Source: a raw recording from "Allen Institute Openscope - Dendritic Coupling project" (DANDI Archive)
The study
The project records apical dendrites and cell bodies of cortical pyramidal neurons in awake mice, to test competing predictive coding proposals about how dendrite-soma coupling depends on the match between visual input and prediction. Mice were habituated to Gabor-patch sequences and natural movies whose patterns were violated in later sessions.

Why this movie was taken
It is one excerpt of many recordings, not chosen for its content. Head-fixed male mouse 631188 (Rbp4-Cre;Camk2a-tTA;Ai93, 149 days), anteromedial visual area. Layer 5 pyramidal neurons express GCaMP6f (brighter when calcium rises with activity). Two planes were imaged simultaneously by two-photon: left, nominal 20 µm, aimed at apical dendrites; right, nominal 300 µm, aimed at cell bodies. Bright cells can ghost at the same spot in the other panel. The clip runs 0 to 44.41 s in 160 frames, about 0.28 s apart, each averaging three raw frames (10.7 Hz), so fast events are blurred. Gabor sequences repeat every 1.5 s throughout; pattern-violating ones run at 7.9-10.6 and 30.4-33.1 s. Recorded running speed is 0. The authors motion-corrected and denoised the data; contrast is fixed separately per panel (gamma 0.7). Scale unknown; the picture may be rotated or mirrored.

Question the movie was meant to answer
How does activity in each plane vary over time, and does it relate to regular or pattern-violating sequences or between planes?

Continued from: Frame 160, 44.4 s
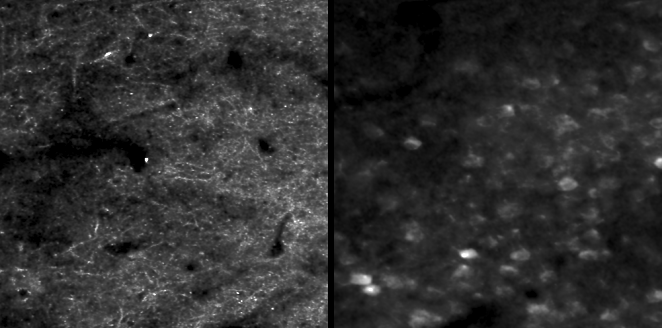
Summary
Layer 5 pyramidal neurons join a deep soma to an apical tuft near the surface. Spikes and dendritic events open calcium channels in either compartment, and GCaMP6f reports that calcium until it is cleared. Throughout the clip, a few neurons at a time fired brief bursts while most stayed near rest. Two distant somata rose together at 15.9 to 16.5 s, followed by three more at 16.8 s. A handful of cells burst again and again: one at 9.2, 10.9, 12.6, 26.0 and 29.0 s among others, another at 16.5, 27.1, 30.2, 34.6 and 43.6 s. Tuft branches flashed most clearly at 7.3, 12.6, 18.7 to 19.3, 26.3, 28.5 to 28.8, 32.1, 36.9, 39.7 and 41.6 s, and usually faded within about a second. Several of these flashes rose with a soma lying below or between the branches (7.3, 26.3, 32.1, 36.9, 39.7 s), and one branch flashed twice with the same edge soma (31.3 and 35.2 s). Several somata kept a high signal from 0.0 to 44.4 s, yet two of them burst, at 31.3 and 35.2 s and at 39.7 s. A last tuft event at 44.4 s had no matching soma.

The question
The movie answers this partly. Variation over time is clear: both planes show sparse, brief, shifting events. Some somata follow the regular sequence. Across the cells that burst at least three times, onsets cluster at a 1.5 s period more tightly than onsets shifted at random within a cycle. One cell started 0.9 to 1.0 s into a sequence in all five main bursts; another started 1.1 to 1.5 s in for ten of eleven. In other clips checked the same way, this mouse showed no 1.5 s rhythm during natural movies and a weaker one the next day, and another mouse showed none, so the locking needs longer data. Tuft branches repeated too rarely to test. A violation response is not established. Somatic onsets were about as frequent during violating sequences (2.0 per second over the field) as during regular ones (2.4 per second). Somata were already rising at 7.0 to 7.3 s and 29.6 to 29.9 s, before each violation. In a related study only the fourth image breaks the pattern [PMC10860604], so the first unexpected images may have come only at about 8.8 and 31.3 s. Onsets did follow at 31.3 to 32.4 s, but equally strong bursts came during regular sequences (16.5, 30.2, 36.9, 43.6 s). Between planes, the best matches are the twice-lit branch and the groups at 26.3, 32.1 and 36.9 s. Unmatched tuft events (12.6, 28.5, 41.6, 44.4 s) and somatic bursts (30.2, 43.6 s) show that coincidence is inconsistent, but with no trunk traced they do not demonstrate decoupling.

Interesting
First, presumed tufts joined only the larger bursts of their soma. The branches above one soma lit at 32.1 s but not in its weaker bursts at 8.1 and 27.4 s, and those near another lit at 26.3 s but not at 41.9 s. In V1, about 40% of somatic events fade before reaching the tuft, mainly small ones [PMC6974354]. Confidence is moderate, since parentage is inferred. Sparse labelling with a z-stack tracing each trunk, then fast two-plane imaging, would test it.

Second, neurons fired at different fixed moments of the sequence. They may prefer particular images or the blank, or form a learned temporal order. I am fairly confident of the timing in the most active cells but not of the cause. Repeating the sequence with images reordered or the period changed would separate these.

Third, thin processes usually dimmed before the presumed parent soma (16.2 to 16.8, 26.3 to 26.8, 35.2 to 35.5 s), with half-decays near 0.35 s against 0.6 s in the soma at 26.3 s. At 32.1 to 32.7 s, however, branches and soma fell together. Faster clearance through a high surface-to-volume ratio is likely; shorter dendritic events or somatic spiking that no longer invades the tuft are alternatives. Confidence is moderate. Evoking known spike numbers in a filled neuron while imaging both compartments at high speed would test it.

